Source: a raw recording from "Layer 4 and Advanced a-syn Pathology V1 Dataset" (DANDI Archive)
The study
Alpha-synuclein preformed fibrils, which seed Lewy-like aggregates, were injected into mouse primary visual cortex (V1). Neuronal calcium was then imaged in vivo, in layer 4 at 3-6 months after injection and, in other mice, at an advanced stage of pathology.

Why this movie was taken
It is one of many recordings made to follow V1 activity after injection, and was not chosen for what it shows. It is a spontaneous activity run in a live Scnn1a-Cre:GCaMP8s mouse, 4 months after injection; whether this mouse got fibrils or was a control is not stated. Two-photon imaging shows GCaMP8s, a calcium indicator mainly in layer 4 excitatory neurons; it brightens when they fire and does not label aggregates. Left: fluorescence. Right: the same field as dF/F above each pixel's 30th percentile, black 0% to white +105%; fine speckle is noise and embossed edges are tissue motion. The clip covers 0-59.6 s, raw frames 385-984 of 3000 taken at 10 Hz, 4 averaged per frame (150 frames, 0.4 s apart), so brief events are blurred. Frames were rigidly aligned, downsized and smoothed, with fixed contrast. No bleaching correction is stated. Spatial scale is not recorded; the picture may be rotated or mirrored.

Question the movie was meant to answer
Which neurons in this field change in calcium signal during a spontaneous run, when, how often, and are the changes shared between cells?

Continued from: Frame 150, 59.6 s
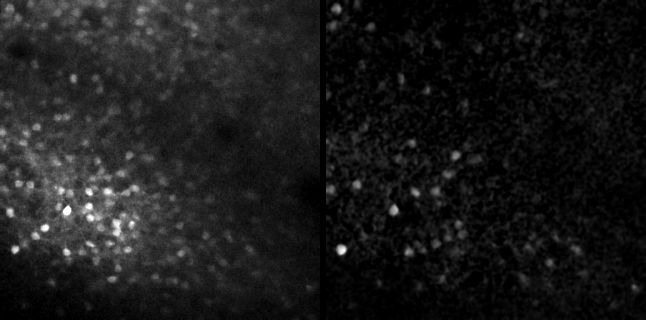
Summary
Layer 4 excitatory neurons in V1 receive thalamic and local input and amplify it through recurrent connections, while inhibition limits their spread. Spikes admit calcium that binds GCaMP8s, so a bright soma reports recent firing. During this minute, activity passed among small, changing sets of neurons, several of which fired again and again. One low cluster soma burst with its processes lit at 0.4–0.8 s, again at 4.4–5.2 s and again near 27.6 s. A lower-margin soma burst at 15.6, 38–40 and 48.8 s, lighting the same ascending process. Two neighbours below the cluster fired together at 10.4 and 12.4 s. About two dozen somata were active near 19.6–22 s, but only two to four from 33.2 to 36.8 s, although an edge neuron stayed bright. Diffuse signal rose by about 11–15% across the whole field at 14.4–14.8 and 48.8–49.2 s while raw somata also brightened, so displacement or blur does not explain it. It fell to about 10% below baseline at 54.4 s, and about a dozen previously quiet somata came on within the next 0.8 s. Motion gives the embossed edges at 11–14, 22 and 42–46 s.

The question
Largely answered for which cells and when, partly for sharing. Of about 180 somata that became clearly bright at least once, most had one to a few detectable events in the minute and a minority had five or more; the exact counts depend on the threshold, and 0.4 s averaging hides brief events and spike rates. About eleven somata stood out at a typical moment. A soma standing out at 0.0 s has dimmed by 10.4 s and is bright at 22.0 s. A lower-edge soma was active at 7.2–9.2, 19.6–22.8 and 54.8–59.6 s. Sharing is slow and weak rather than absent: the number of active somata varies more than it would if cells fired independently, and diffuse signal moves across the field, yet pairwise correlations average near zero and no volley recruits most cells. The onsets near 10.4 s are not unusually bunched overall; those at 54.8–55.2 s are. Field-wide swings of similar size appear in other runs of this mouse and in another mouse, so they are not peculiar to this clip, and an optical or excitation contribution is not excluded. Treatment is unstated, so nothing here can be tied to pathology.

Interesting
1. Processes light with strong bursts and fade before their somata (15.6, 17.2–17.6, 38.8–40.8, 48.8–49.6, 57.2–57.6 s). Back-propagating spikes with faster dendritic clearance could explain this. Some of the brightest somata reach the display ceiling, which hides their early decay, but the lower-margin soma stayed below the dF/F ceiling at 40.8 s and still held about half its signal when its process was gone. I am confident of the pattern and less sure of the mechanism. Faster imaging of soma and dendrite, with targeted patch recording, would test it.

2. Neurons differ in event duration: a low cluster soma peaks at 58.8 s and has halved by 59.6 s, while a lower-margin cell stays bright for about five seconds. This could reflect sustained input, intrinsic excitability or differing calcium buffering. I am moderately confident that firing differs. Simultaneous electrophysiology and repeated sessions would test whether it is a stable cell property.

3. Diffuse signal rises across the field near 14.4 and 49 s, and a patch of sparse-region neuropil with nearby somata rises at the same place near 18 and 49 s. In other work V1 neuropil is coherent over at least 200 µm (PMC5519560). Thalamic, recurrent or arousal-related input could drive this. My confidence in a biological cause is moderate, because somata keep their contrast, but excitation changes are not ruled out. A calcium-insensitive reference channel, with pupil, locomotion and thalamic axon recordings, would separate these.

